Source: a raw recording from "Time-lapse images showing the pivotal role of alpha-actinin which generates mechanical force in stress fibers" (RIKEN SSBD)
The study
The authors reduce the actin crosslinker alpha-actinin in mouse C2C12 myoblasts with an shRNA against all four isoforms, and compare these cells with cells expressing a non-targeting shRNA. The recordings cover myosin IIA and actin in stress fibers, FRAP of actin, and cell migration.

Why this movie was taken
It is the non-targeting control for the FRAP comparison with knockdown cells. A live myoblast expresses GFP-actin (grey), in one confocal plane. Field 57 µm wide, 0.112 µm per pixel (enlarged 2x); 125 frames about 0.494 s apart, 0 to 61.2 s. Frame 1 is the only pre-bleach image. Frames 2-4 are black placeholders for a pause in imaging, during which a region of about 1.6 x 3.6 µm on a stress fiber was bleached (405 nm, 0.5 s). Frame 5 (1.9 s) is the first post-bleach image. The bleached region lies about 15% of the width from the left and 55% of the height from the top (inferred from the images). The pulse is meant to darken the GFP, not to cut the fiber. Light spatial smoothing, fixed contrast (gamma 0.75); no correction for drift or imaging bleaching.

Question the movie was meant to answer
In a control cell, does GFP-actin fluorescence in the bleached part of the stress fiber change over the following minute, and if so how much and how fast?

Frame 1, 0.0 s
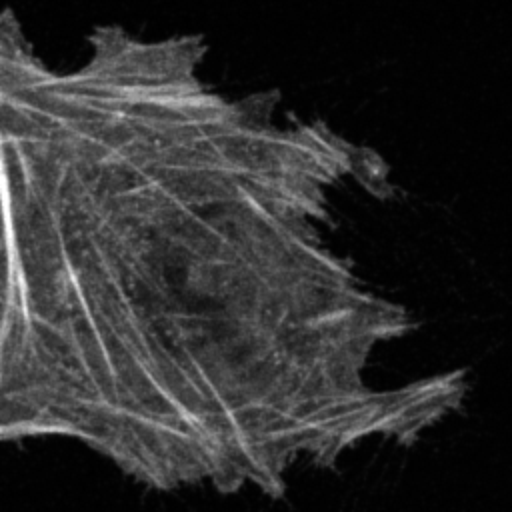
This myoblast is holding itself spread and under tension with a network of stress fibers, bundles of actin filaments that in such cells are crosslinked by alpha-actinin, pulled on by myosin IIA and usually anchored at focal adhesions. GFP-actin marks filaments and unpolymerized subunits alike, so the fibers stand out where actin is densely bundled, while the haze between them probably combines diffusing monomer with fine meshwork. Thick bundles line the concave cell edges, as expected where contractile cables span between adhesions, and straighter fibers cross the interior toward the pointed, spiky margins. The darker patches in the central cell body are probably organelles or part of the nucleus excluding actin.

The non-targeting shRNA should leave alpha-actinin at normal levels, although only actin is visible here. The fiber about to be bleached is a straight, isolated interior bundle, bright and continuous through the target site, so its actin is intact and this image sets the pre-bleach reference. Bleaching will darken GFP on subunits already in the bundle without removing them. Apart from GFP that may revert from a temporary dark state (PMC4169462), returning signal must come from unbleached actin: monomers diffusing in within seconds at most, then slower filament assembly and turnover, or filaments sliding along the fiber. A single image cannot show which of these operates, or how fast.

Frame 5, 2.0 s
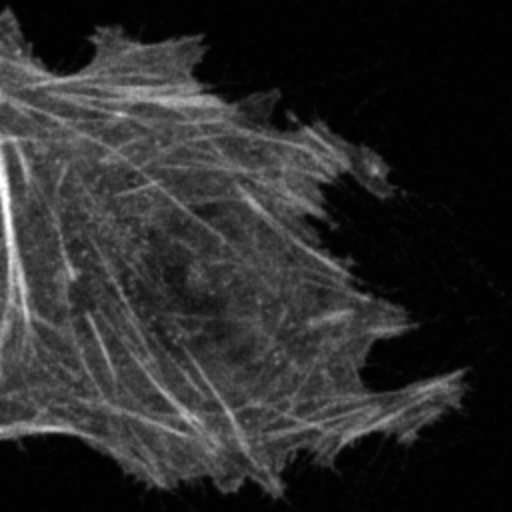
The bleach has darkened GFP on actin in a stretch of this stress fiber about 4 µm long, leaving no measurable fiber signal above the surrounding haze. Most of the bundle's actin is therefore held in filaments and did not exchange during the pulse and the second or so after it. The haze beside the dark stretch has also lost about half its signal, so the pulse bleached a wider patch of diffuse actin as well. A faint grey level persists in the gap, about a sixth of the fiber's earlier brightness. Some of it is probably unbleached monomer that has already diffused in.

The fiber is probably not severed. Its two visible ends still lie on the original line, and the bright spot just above the gap has kept its place, whereas cut stress fibers in other cells recoil by micrometers within seconds. The upper end has dimmed most strongly right next to the gap and hardly at all a micrometer farther up, which fits stray bleaching better than a focus shift. Neighbouring fibers and the cell margins barely change, so there is no sign of a wider loss of tension. This frame sets the starting point for recovery.

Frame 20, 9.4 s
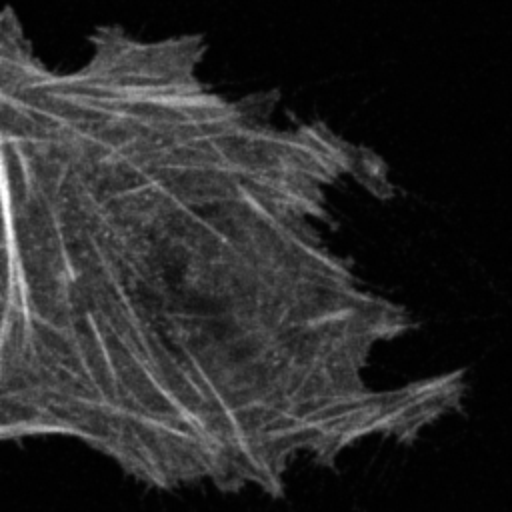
Diffuse actin is already refilling the bleached patch, while the bundle itself has barely exchanged after about 7.5 s. The dark area around the missing stretch brightens steadily: its haze climbs from about half to two thirds of the pre-bleach level, and the signal on the fiber's path rises with it, from roughly 16% to 27%. Almost none of this is bundled actin, since no filament line stands out above the haze. Reversal of GFP from a dark state would have brought the fiber back too, so it contributes little; unbleached actin is arriving instead. Freely diffusing monomer would cross a few micrometers within about a second, so this slower refill probably reflects exchange in the fine meshwork. Release and replacement of subunits in the stable, crosslinked filaments is slower still.

The gap's borders have not shifted or closed in by as much as 0.1 µm, so unbleached filaments are not visibly sliding into it. The lack of delayed recoil further supports an intact fiber. Neighboring bundles and spiky margins hold their layout. Small actin puncta in the cell body, probably vesicles or actin patches, mostly keep their places for several seconds while some appear or vanish.

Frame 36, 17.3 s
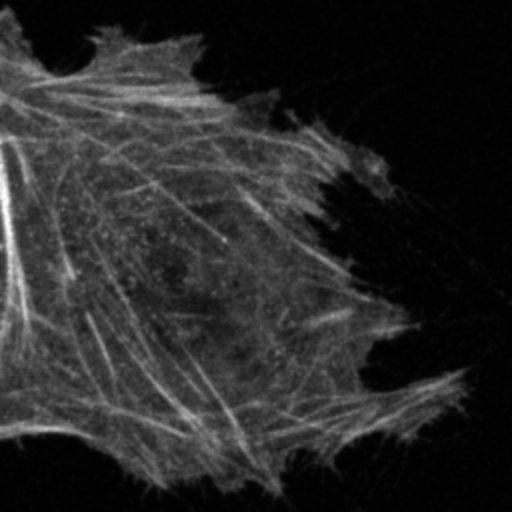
The diffuse actin around the bleached segment keeps refilling, but the bundle still holds mostly its old, darkened actin about 15 s after the first post-bleach image. The haze now stands near three quarters of its pre-bleach level, and the patch that was dark just after the pulse has almost merged with its surroundings. No distinct fiber line stands out across the gap. Two pools of actin therefore behave differently in the same spot: the diffuse or meshwork actin exchanges over roughly ten seconds, while subunits in this crosslinked bundle are released and replaced much more slowly. Both ends of the gap keep their positions, so neither filament sliding nor recoil is detectable.

Some 8-10 µm up the same fiber, beyond the bleach, two fine strands meet the bundle: a bowed one, which dims somewhat in this interval, and a straighter one, which does not change. The bowed strand was present from the start, so its dimming is more likely a small focus change than disassembly. Its bow suggests it carries little tension. Most actin puncta around the cell center persist for several seconds, and the thick bundles stay put.

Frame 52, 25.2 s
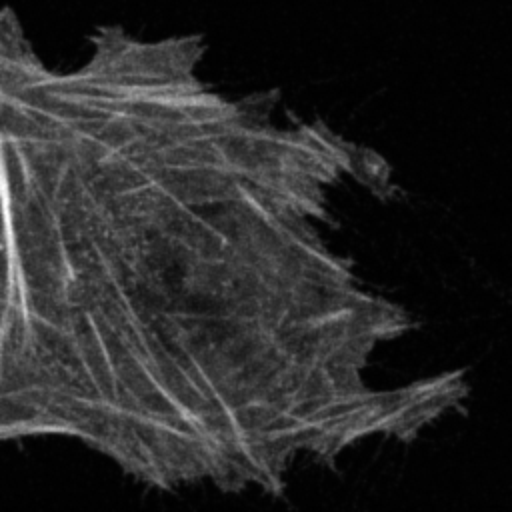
The bleached bundle is still keeping its original actin: about 23 s after the first post-bleach image, no continuous fiber line crosses the gap. The refill of diffuse actin around it is slowing, with the haze now a little above four fifths of its pre-bleach level. The signal along the fiber's path has about doubled since the bleach, to a third of its earlier brightness, but nearly all of that is haze. Any return of the fiber above the haze is at most a few percent of its original strength, within the measuring error. Its two ends still face each other along the original axis without closing in or pulling apart. Exchange in this bundle therefore looks slow beyond 20 s, as expected if most subunits sit in long-lived filaments.

The two thin strands farther up the same fiber both persist. Their apparent links to the bundle come and go between single frames without a lasting change, so I would not read assembly or flexing into them. The thick neighboring bundles hold their positions, so the surrounding contractile network appears mechanically steady.

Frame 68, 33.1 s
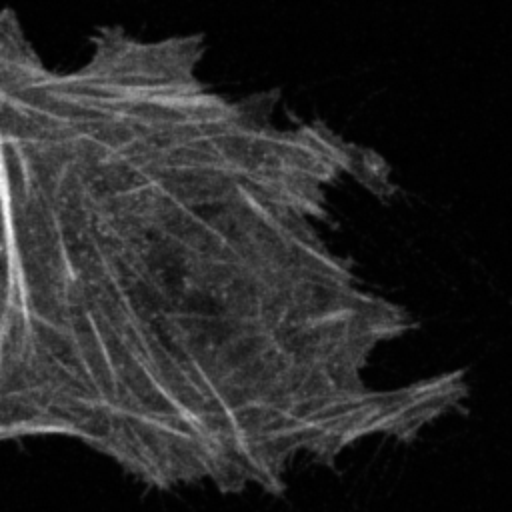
The bleached stretch of bundle still has not visibly replaced its darkened actin, about 31 s after the first post-bleach image. Diffuse actin in the patch is close to its plateau, at roughly 86% of the pre-bleach haze, so supply of unbleached actin is not what holds the fiber back. The gap lies between the same two ends, with no continuous fiber line across it. Filament turnover here remains slow, and most subunits probably stay in place for longer than half a minute. The ends have neither approached nor separated measurably, which again argues against sliding or severing. The upper flank has dimmed only as much as the whole cell does under imaging, so the bundle is not losing actin there.

The long, thin fiber crossing the cell body weakens somewhat along part of its length during this interval. It keeps its course, so a slight focus shift is more likely than disassembly. The slack strand farther up the bleached fiber and the thick bundles hold their layout.

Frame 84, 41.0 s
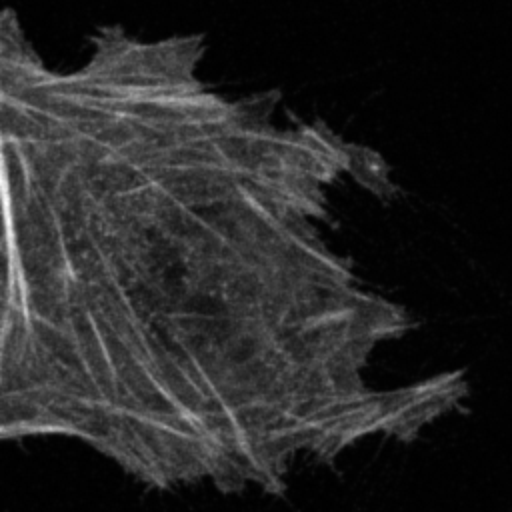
The bleached segment still keeps most of its darkened actin, about 39 s after the first post-bleach image. No clear fiber line crosses the gap, and its ends neither approach nor separate measurably. The haze around it changes little now, at nearly nine tenths of its pre-bleach level, so the quickly exchanging actin has largely recovered. A diffuse actin patch beside the upper end is slightly clearer in the second half of this interval. It lies off the fiber axis and outside the gap, so it is probably local meshwork or a slight focus change rather than recovery of the bundle.

A thin diagonal fiber above the cell center looks kinked in many of these frames and straighter in the last few, where it appears to meet a bundle from the upper cell edge. The fiber itself shifts sideways by only about 0.1 µm, and the connecting stretch flickers in and out between frames. A small flexing movement or a stretch passing through the focal plane would both explain this; actin alone cannot separate them. The slack strand near the bleached fiber persists, and thick bundles stay still.

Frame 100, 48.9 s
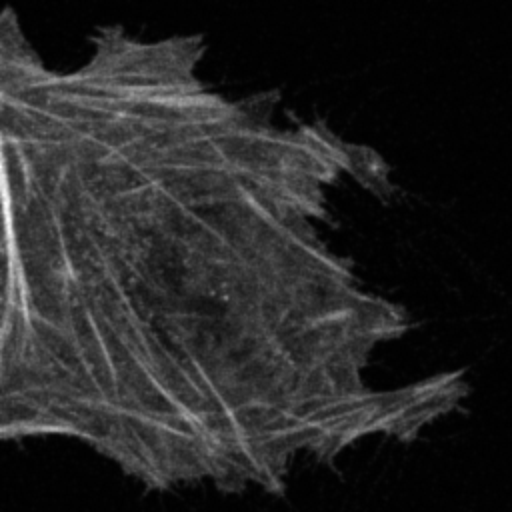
The bleached segment is still built mainly from its original, darkened actin, about 47 s after the first post-bleach image. No clear fiber line spans the gap and its two ends keep their positions, so filament sliding remains undetectable and subunit exchange in the bundle remains slow. The signal along the fiber's path does not rise further in this interval and stays near 37% of its pre-bleach level, because the diffuse actin that supplied most of the recovery has nearly levelled off.

The upper part of the thin diagonal fiber looks offset from the upper bundle for several seconds, then forms a nearly continuous straight line by the end. The fiber does not measurably move sideways during this time, so the change comes from the connecting stretch becoming visible, which fits movement through the focal plane better than alignment under tension. Both fine strands above the bleached fiber remain in place without a lasting change. Thick bundles and cell margins hold their layout, so the network as a whole stays mechanically steady.

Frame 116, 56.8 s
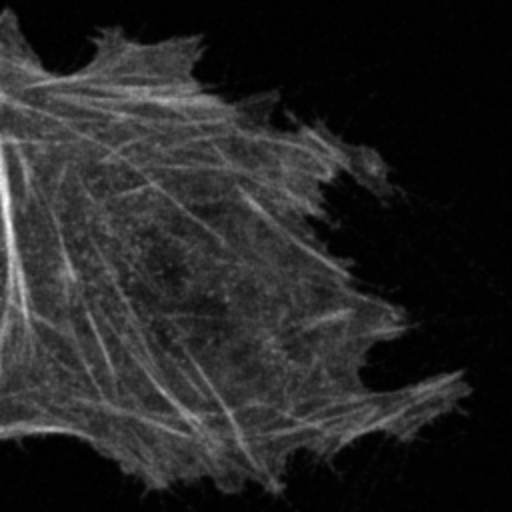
The bleached segment still consists mostly of its original actin about 55 s after the first post-bleach image, but a trace of the fiber may now be returning. A very faint line along the old axis can be made out when successive frames are compared, standing above the haze by roughly a tenth of the fiber's original strength, with an error about half as large. Including haze, the signal there is about 40% of its pre-bleach level once imaging bleaching is allowed for. The gap is still about 3.8 µm long between nearly the same two ends, so the trace comes from subunit exchange within the bundle rather than filaments sliding in. Most subunits therefore probably take minutes to be replaced, as reported for stress fibers in other cells (PMC9639824).

Farther up the fiber, the bowed strand and the straighter path are visible together, so two fine branches join the bundle, and neither shows a lasting change. The thin diagonal fiber above the cell center goes from straight to offset and back in appearance, with a shift of no more than about 0.1 µm, while the thick bundles stay put.

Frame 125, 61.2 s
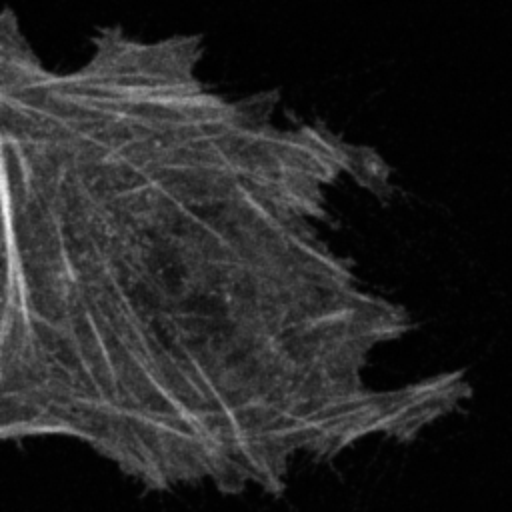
The bleached bundle ends the minute still built mainly from the actin it had at bleaching. About 59 s after the first post-bleach image, the signal on its path has regained close to 30% of what the bleach removed, but about two thirds of that gain is diffuse actin, which is back to about nine tenths of its earlier level. Only a very faint line, near a tenth of the original fiber and not far above the error, crosses the gap. The dark stretch remains roughly 4 µm long, and its ends have closed by about 0.1 µm at most. The movie is too short to separate subunits that exchange over minutes from a truly immobile fraction. Because the fiber never clearly brightens again, its continuity is inferred mainly from the lack of recoil.

The fine branches farther up the fiber and the thin diagonal fiber vary slightly from frame to frame without net change. Thick bundles and cell margins hold still. Alpha-actinin crosslinking may help retain the subunits, but only comparison with knockdown cells can test that.

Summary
This myoblast keeps its spread shape with actin stress fibers that probably carry myosin-driven tension between adhesions, although only actin is labelled. At 0.0 s the target fiber is continuous. By 2.0 s bleaching has darkened GFP-actin along about 4 µm of it, so most actin there was held in filaments rather than freely exchanging, and it has also halved the haze around it. Two pools then separate. Diffuse actin refills the dark patch with a half-time of about 11 s and reaches nearly nine tenths of its earlier level. The fiber itself stays missing, apart from a very faint line late on. Monomer diffusion should be faster than either, so exchange in fine meshwork probably paces the refill, and slow release and replacement of filament subunits limits the bundle. The ends close by no more than about 0.1 µm and do not recoil, which argues against sliding and severing, though continuity through the dark stretch is inferred.

Thick bundles hold still to within about 0.1 µm and the cell outline barely changes. Puncta around the cell center are less stable than bundles, but about half are still in place 20 s later. A thin diagonal fiber looks bent at 33 s and straight at 49 s, with a sideways shift of only about 0.15 µm.

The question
Yes, partly. Allowing for imaging bleaching, GFP-actin signal on the fiber's path rises from 16% of its pre-bleach level at 2.0 s to 27% at 9.4 s, 33% at 25 s, 37% at 41 s and 40% at 61.2 s, which is close to 30% of what the bleach removed. The rise has a half-time of about 12 s. About two thirds of it is diffuse actin in the haze. Above the haze, the fiber regains only about 10% of its original strength, with an error near 5%, and mostly in the last ten seconds. One pre-bleach image, contrast-adjusted video and uncertain focus limit these numbers, and a longer recording is needed to separate slow exchange from an immobile fraction. One control fiber cannot show alpha-actinin's role; that needs knockdown cells and replicates.

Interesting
1. Diffuse actin and bundled actin recover at very different rates in the same spot. I am sure of the difference, less sure what the diffuse pool is. Bleaching a fiber-free patch, and repeating both with an actin-polymerization inhibitor, would show whether meshwork turnover sets the 11 s half-time.

2. The gap's ends stay in place to about 0.1 µm over a minute. The bundle may be under balanced tension, with no net local shortening or stretching. I am fairly sure of the stillness, not of its cause. Bleached stripes along one fiber, followed before and after blebbistatin, would test this.

3. Central actin puncta come and go over tens of seconds, with bright ones near the cell center at 48.9 s. They could be actin on vesicles or actin patches; their identity is a guess. Membrane or endocytic markers and Arp2/3 inhibition would test it.

